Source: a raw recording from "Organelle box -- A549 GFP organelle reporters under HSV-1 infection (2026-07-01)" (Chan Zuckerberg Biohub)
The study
Live human A549 lung adenocarcinoma cells, each well carrying one GFP-tagged organelle marker, are left uninfected or infected with mCherry-tagged herpes simplex virus 1 (HSV-1) at MOI 3 and imaged on a spinning-disk confocal.

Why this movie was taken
It is one of 16 infected fields filmed with GFP-tagged ACTB, a marker for the actin cytoskeleton; 9 uninfected fields from well A4 serve as controls. It was not chosen for what it shows. Top left: GFP-ACTB, a maximum projection that may not span the whole cell depth. Top right: label-free phase, one plane. Bottom left: the virus's mCherry, which fills infected cells, one plane. Bottom right: Hoechst (DNA), one plane. There are 7 frames, at 0, 3, 6, 9, 12, 15 and 18 h after virus was added; 0.351 µm per pixel. Fluorescence is reduced in size and shown at gamma 0.7 with fixed contrast, so the brightest parts can saturate. Bleaching, drift and focus are not corrected. Cells can move, divide or detach unseen between frames, and fields of one well may overlap and are not independent replicates.

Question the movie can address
Do the GFP-actin signal, cell shape, nuclei and viral mCherry signal change over 18 h after virus is added, and if so when and in which cells?

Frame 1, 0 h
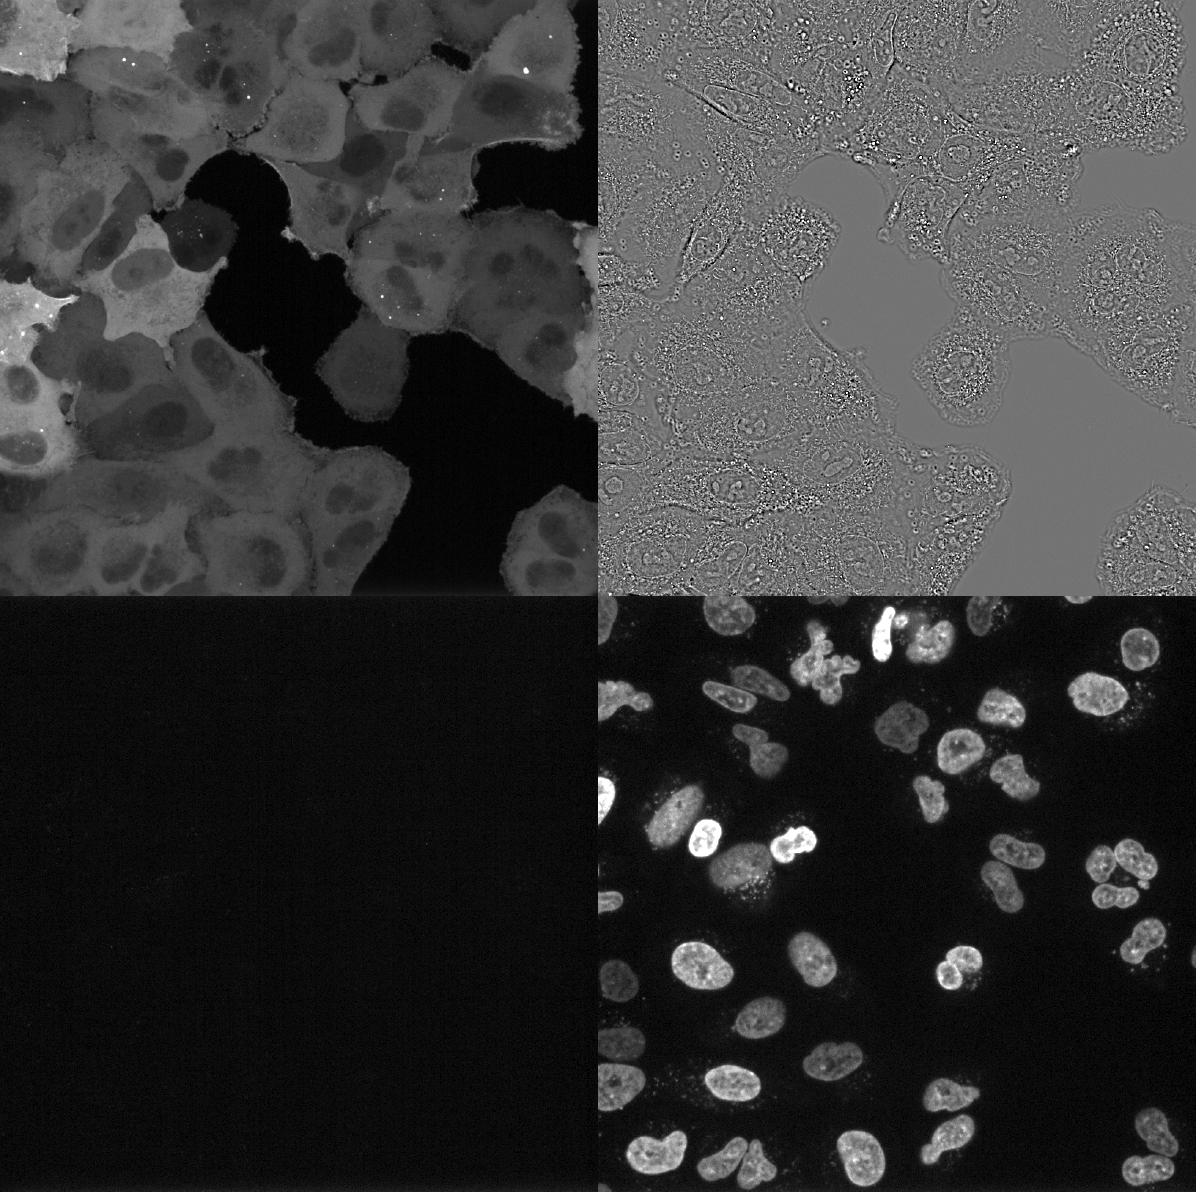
A549 cells are lung epithelial cells that spread flat and hold their shape by cycling actin between soluble monomers and filaments, which push out the edge, tension the cortex and brace contacts with neighbours. HSV-1 must cross this cortex to send its DNA into the nucleus, where viral genes are expressed and genomes copied. In other work, productive infection reorganises host chromatin and eventually rounds the cells. The mCherry should report when viral gene expression becomes detectable in each cell. At MOI 3, random delivery would leave roughly 5% of cells without an infectious particle, so most could respond in the first round.

At 0 h the cells look uninfected: no mCherry rises above background, as expected before viral proteins are made. The cells form broad, spread islands around open gaps. GFP-actin is mostly diffuse in the cytoplasm and weaker in nuclei, suggesting a large soluble pool, with enrichment along ruffled free edges where filaments probably assemble. Few stress fibres are resolved. Expression differs widely between neighbours, and scattered bright puncta may be actin-rich structures or reporter aggregates.

Hoechst shows textured interphase chromatin with dark, nucleolus-like areas. Several nuclei are already lobed or clustered within one cell, so irregular nuclei later cannot by themselves be attributed to virus.

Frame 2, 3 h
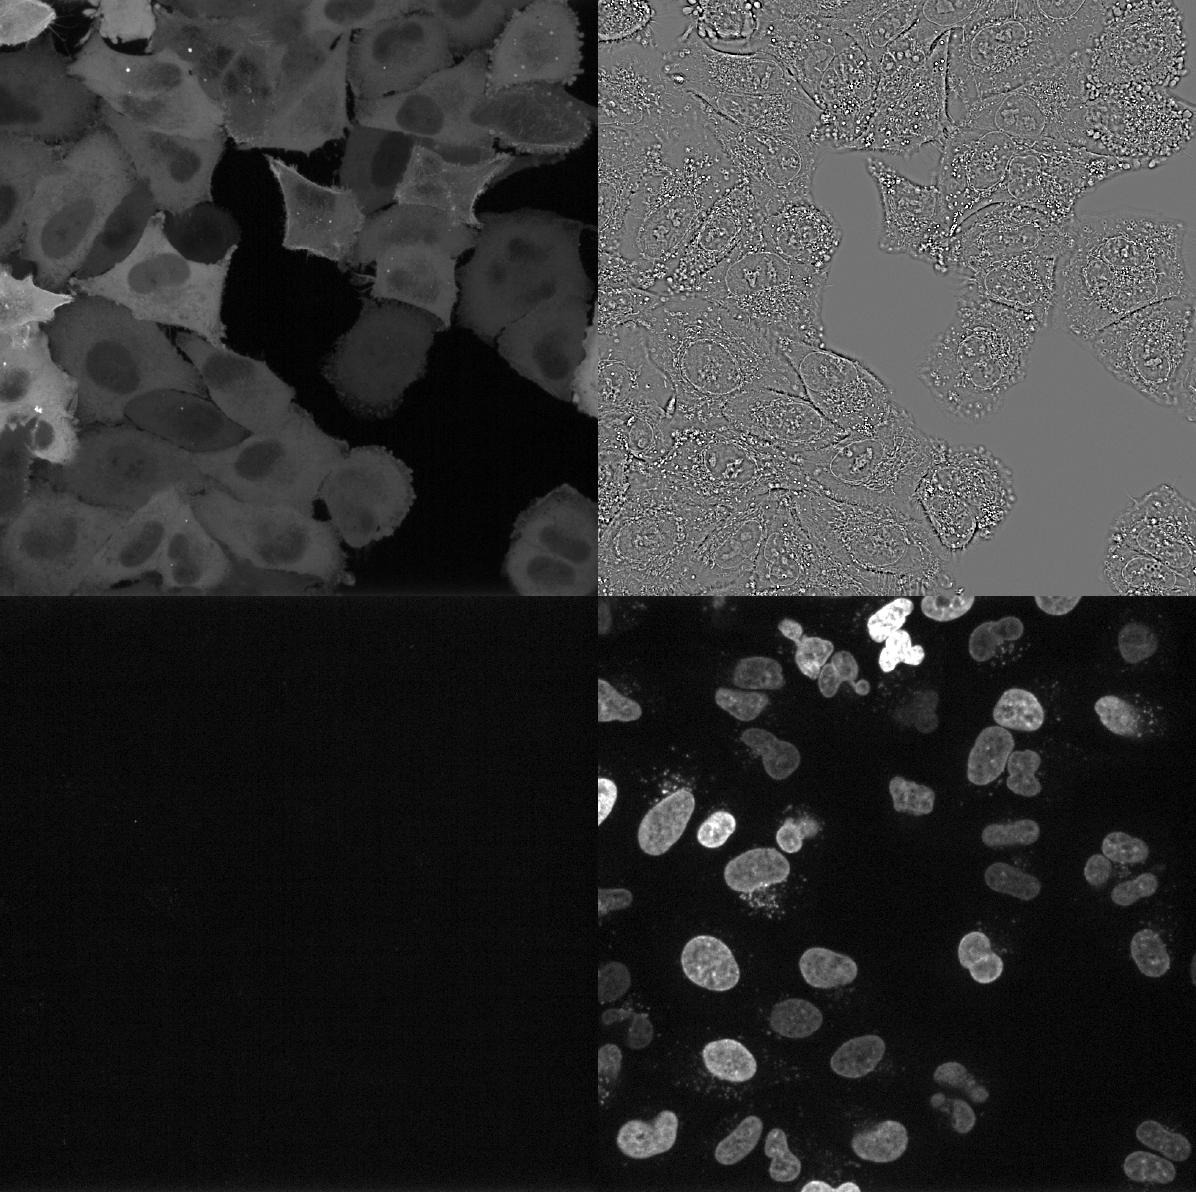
The cells are pulling in and shifting tension within the sheet before any viral mCherry is detectable. Several that lay flat at 0 h now have concave edges drawn out to pointed corners, most clearly beside the central gap, and phase shows sharper borders and narrow clefts between neighbours. This fits actomyosin contracting between a few remaining adhesions. The change is still local, since cells cover about 80% of the field as before. GFP-actin remains mainly diffuse and is dimmer on average, but is stronger along some taut edges and faint fibres, so filaments have probably been redistributed or bundled. One cell at the lower island's edge has become compact, with a spiky margin that may be retraction fibres.

In other work HSV-1 activates Cdc42 and Rac1 signalling to actin during entry (PMC10704452), and viral reporters can switch on within the first hours (PMC5671993), so an early viral effect is possible. Three uninfected fields gained 4-12 percentage points of cover over the same 3 h, whereas this field and two others from its well gained none. That makes ordinary spreading a poor explanation, although one well of each kind cannot exclude a difference in handling. Nuclei have moved with their cells, and most keep textured interphase chromatin, without clear virus-like remodelling.

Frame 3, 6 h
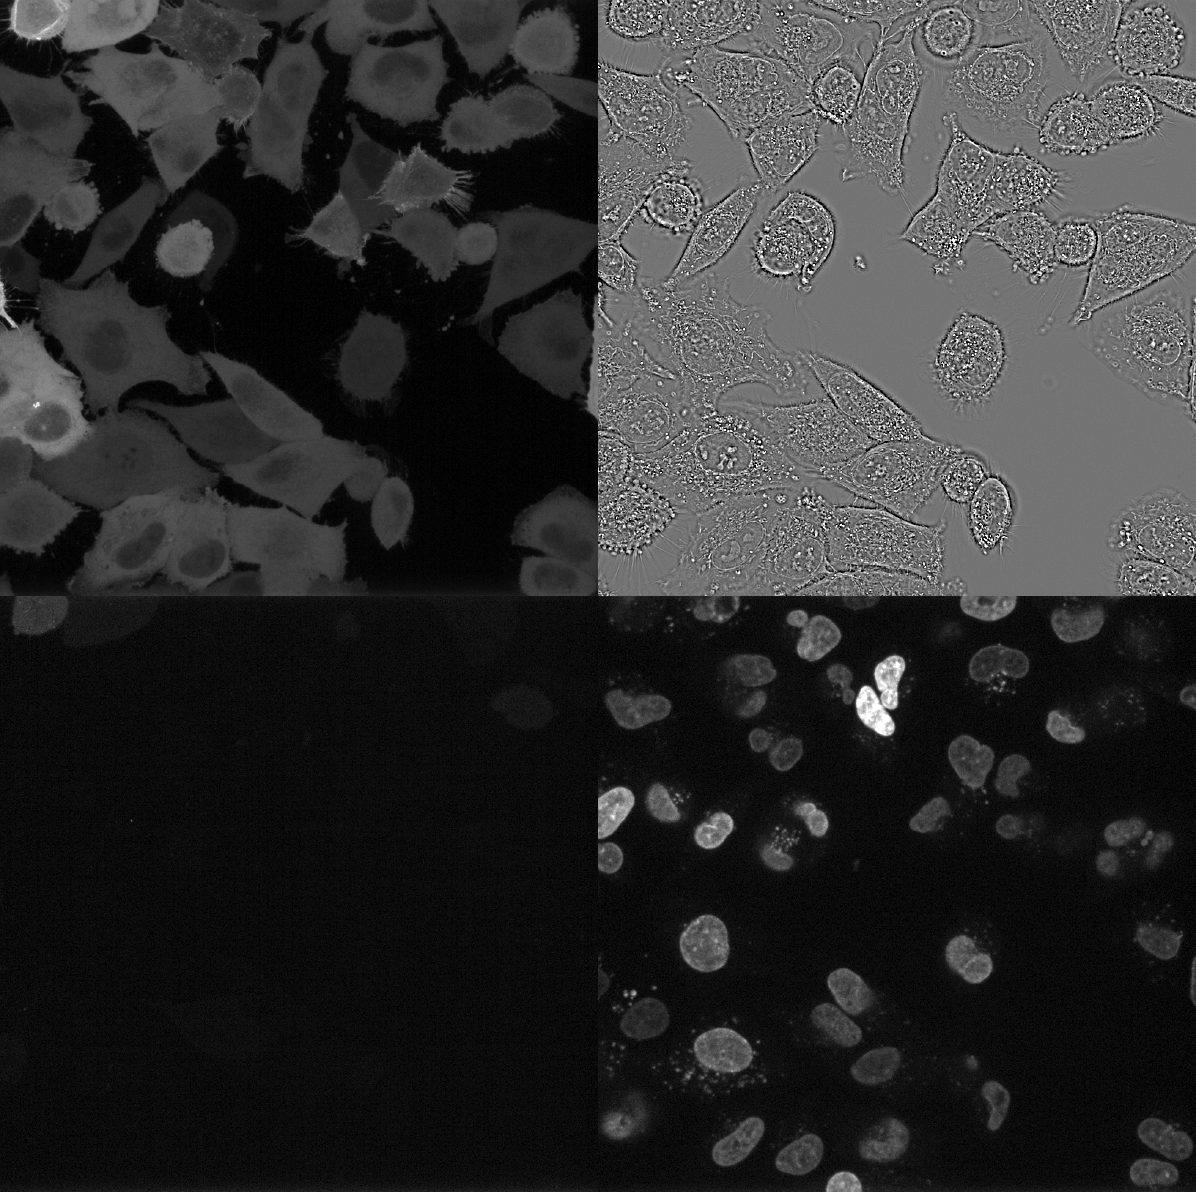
The cells are losing adhesion and contact with one another while viral expression is only just becoming detectable. Gaps have opened through the upper sheet, several cells have rounded, and the cell in the central gap has separated from its neighbours; cover has dropped from about 80% to 66% of the field. GFP-actin spikes around shrunken margins look like retraction fibres, left where contracting cortex pulls away from persisting adhesions. Some rounded cells look brighter in GFP-actin, probably because they are thicker, yet mean GFP-actin over the cell area has fallen by about a third since 0 h, against about 6% in uninfected fields.

Faint mCherry now fills a few cells, clearest at the upper left corner and in one partly rounded cell at upper right. Bleed-through is unlikely to explain it, since a very GFP-bright cell at the left edge lacks mCherry. Most rounded cells remain mCherry-negative, while uninfected fields have gone on spreading to 76-91% cover. Shape therefore probably responds to infection before the reporter accumulates.

Several nuclei in contracted cells are smaller or crescent-shaped, probably deformed by rounding, with some leaving the focal plane; replication-compartment remodelling is not evident.

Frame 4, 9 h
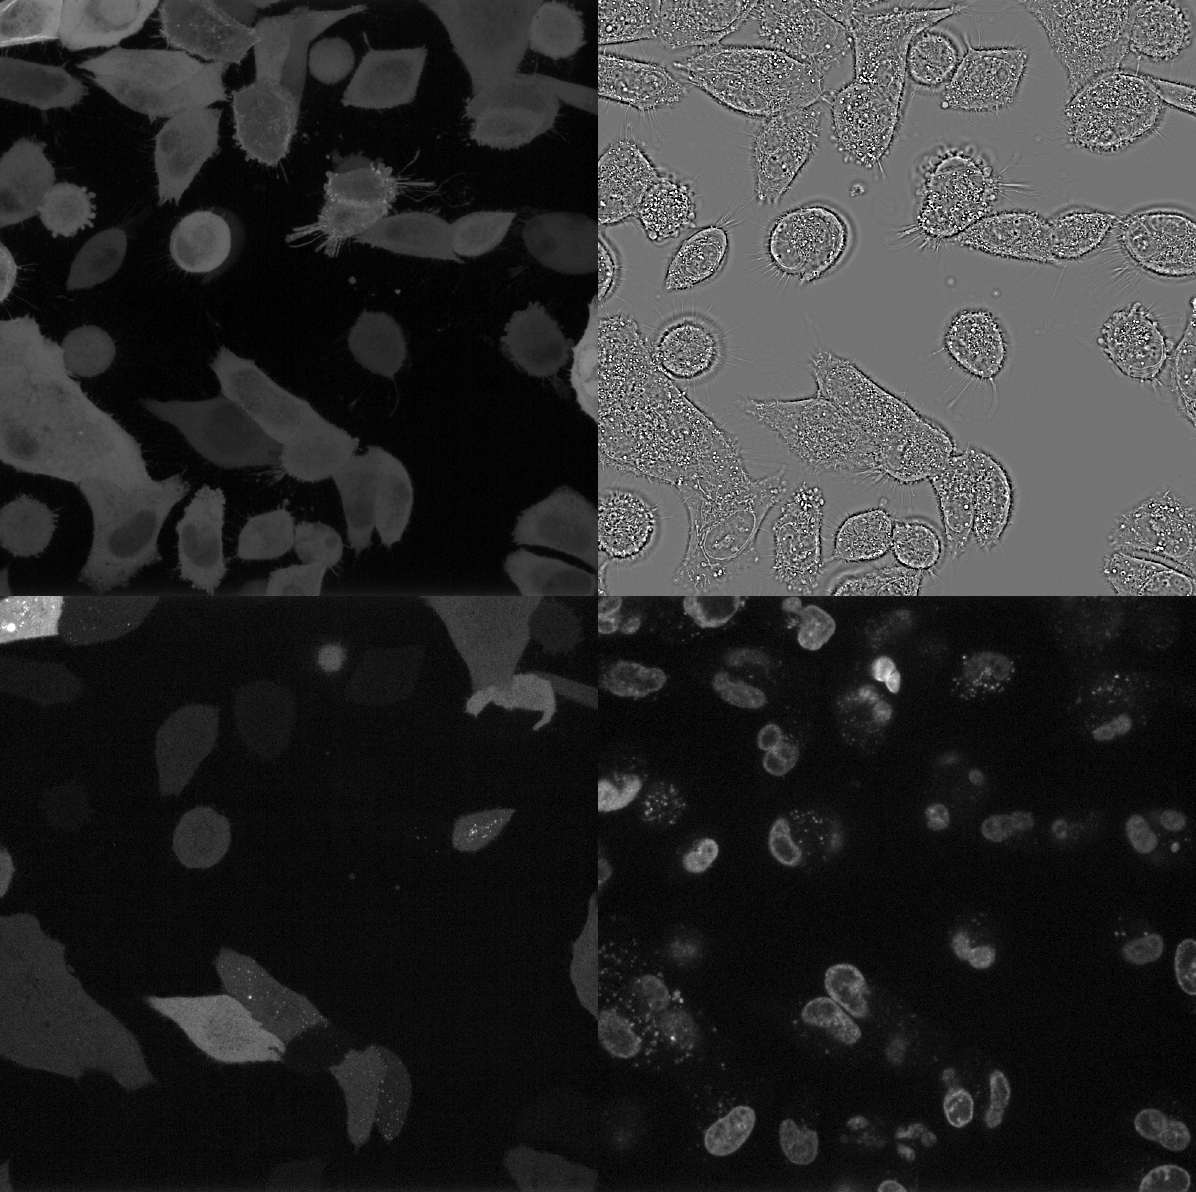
Infection has moved into strong viral gene expression, and contraction has broken the sheet into rounded cells and small clusters. mCherry now fills many cells at very different levels. It is brightest in the upper-left cell that was faint at 6 h and strong in a spindle-shaped cell of the lower cluster, so cells probably differ in viral dose or in when expression began. The compact, retraction-fibred pair in the upper centre and the isolated central cell remain essentially mCherry-negative, so shape change still does not track the reporter cell by cell.

At the left edge, cells with unequal GFP-actin at 6 h have given way to one broad area of even GFP-actin and mCherry holding several nuclei. Fusion by viral glycoproteins would mix their contents this way, though it occurred unseen and cell movement could contribute.

Some nuclei, including two in the lower cluster, now have brighter rims. This could be host chromatin displaced by replication compartments, but rounding and focus limit that reading.

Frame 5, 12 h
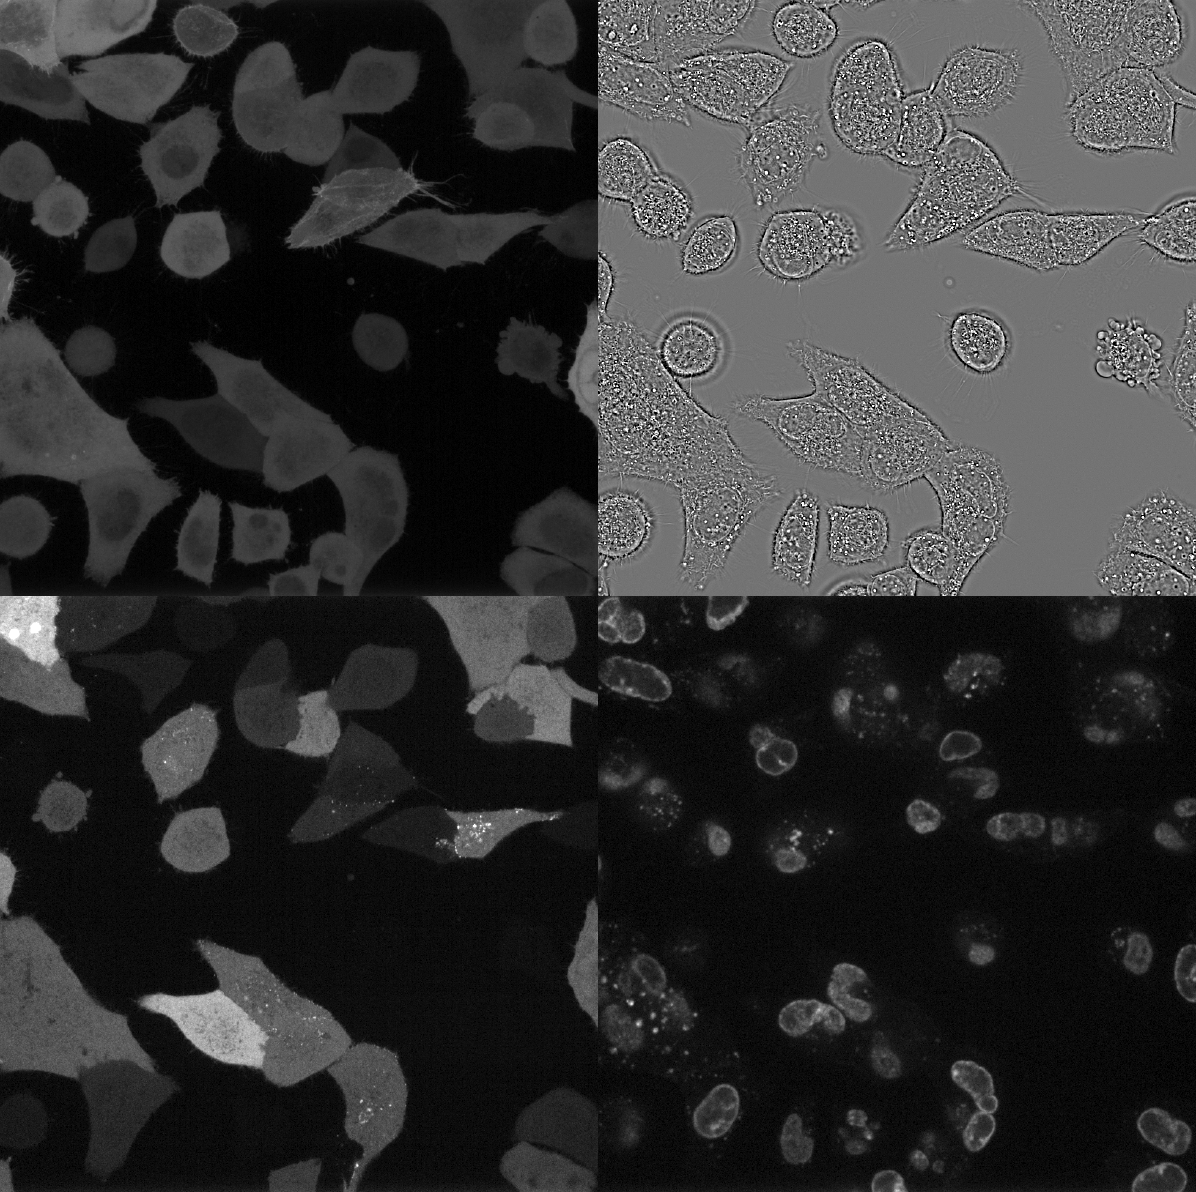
Viral gene expression is now spreading through most of the field: mCherry marks about four-fifths of the cell area, up from two-fifths at 9 h. It rises in cells already positive and appears in several that were dark, including the cell just below the large left-edge syncytium. A later start or a lower viral dose could explain these.

A second fusion is possible. In the lower cluster, the crescent pair with unequal mCherry at 9 h is now one nearly evenly filled body with two main nuclei. The long cell also matches a formerly dark neighbour in mCherry, but separate outlines persist in GFP-actin, so two cells at the same level is an equally good reading there. The bright spindle cell beside them keeps a sharp boundary.

Rounding is not one-way. The retraction-fibred pair's position now holds spread cell bodies, one crossed by long GFP-actin bundles, with only faint mCherry; remaining adhesions probably let it re-extend under tension. By contrast, a nearly mCherry-negative cell at right is blebbing, so its membrane is probably detaching from a stressed cortex, virus-driven or not.

More nuclei show thin bright rims around dim interiors, some in spread cells, strengthening the case for chromatin displaced by replication compartments.

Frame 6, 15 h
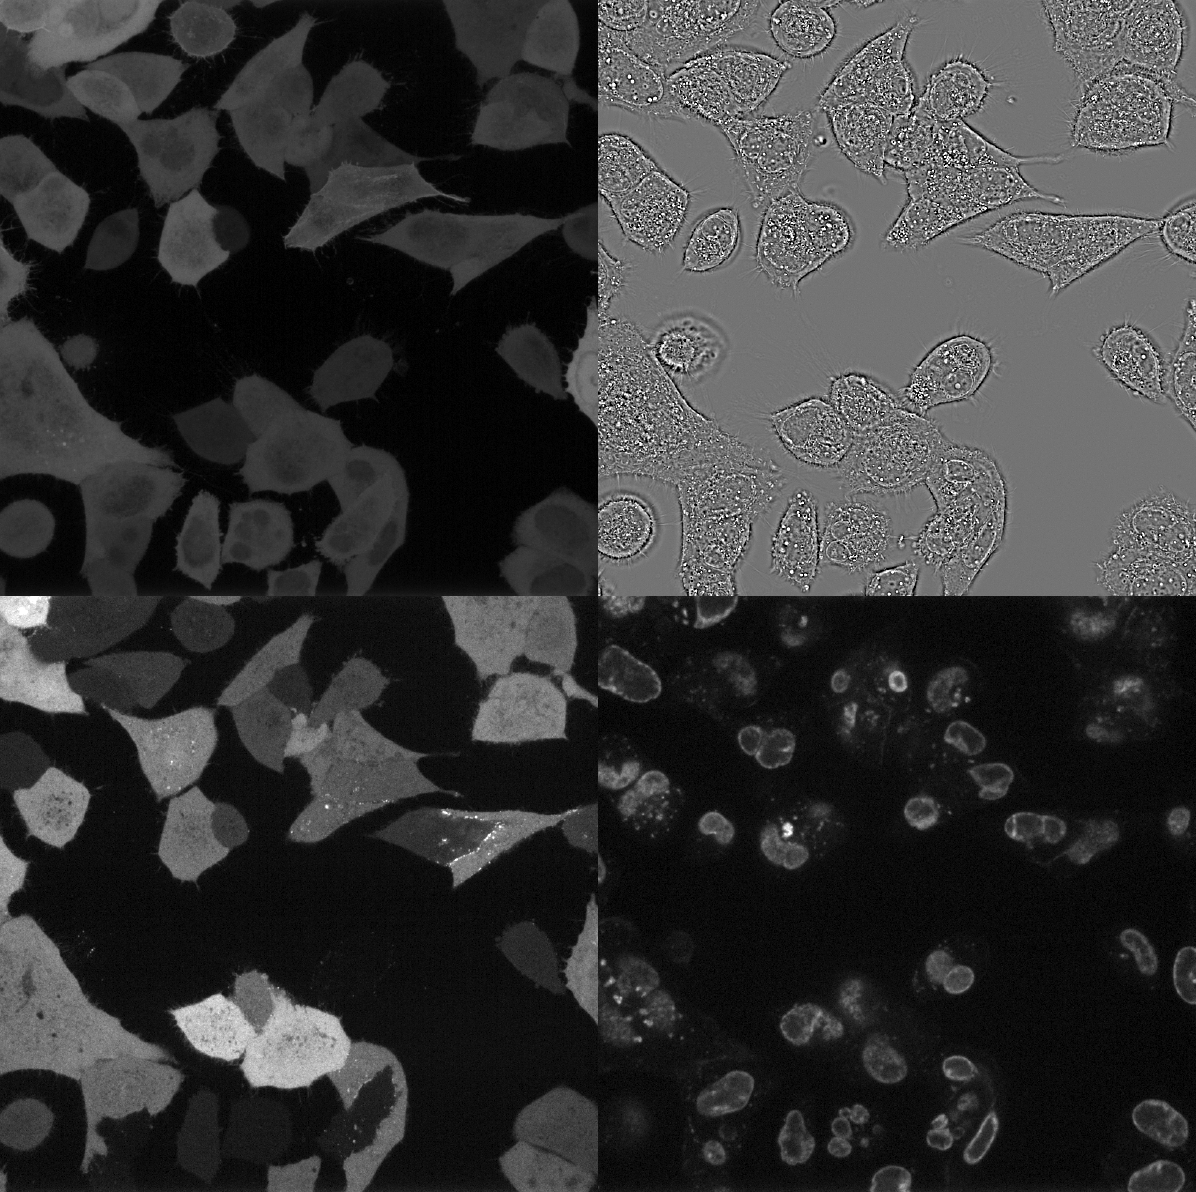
Infected cells keep accumulating viral mCherry while many re-spread, so rounding has not been a route straight to detachment. The rounded left-hand pair now lies flat and joined, with a sharp mCherry difference between its members. The cell blebbing at 12 h is smooth and spread with faint mCherry, so its membrane has probably reattached to the cortex. The bundle-crossed cell still has GFP-actin along its edges as its mCherry rises, but its filaments stand out less than at 12 h. A rounded mCherry-negative cell above the left syncytium is smaller and ringed by a ragged halo; stress, blebbing or lifting off the focal plane could each look like this.

The two fusion candidates in the lower cluster have parted. The crescent remains one continuous, nearly even body with two large rimmed nuclei. It now wraps a dark cell, probably the rounded one that lay beside it at 12 h, which brings its own cluster of small nuclei. The long cell appears to have shortened and holds about half the mCherry of its neighbour, so their match at 12 h probably did not mean shared cytoplasm.

In the right-hand pair, mCherry puncta concentrate along the intact contact. Virions are directed to junctions in other work (PMC8704881), but these could be vesicles or aggregates.

Rimmed nuclei persist, now clear in more spread cells.

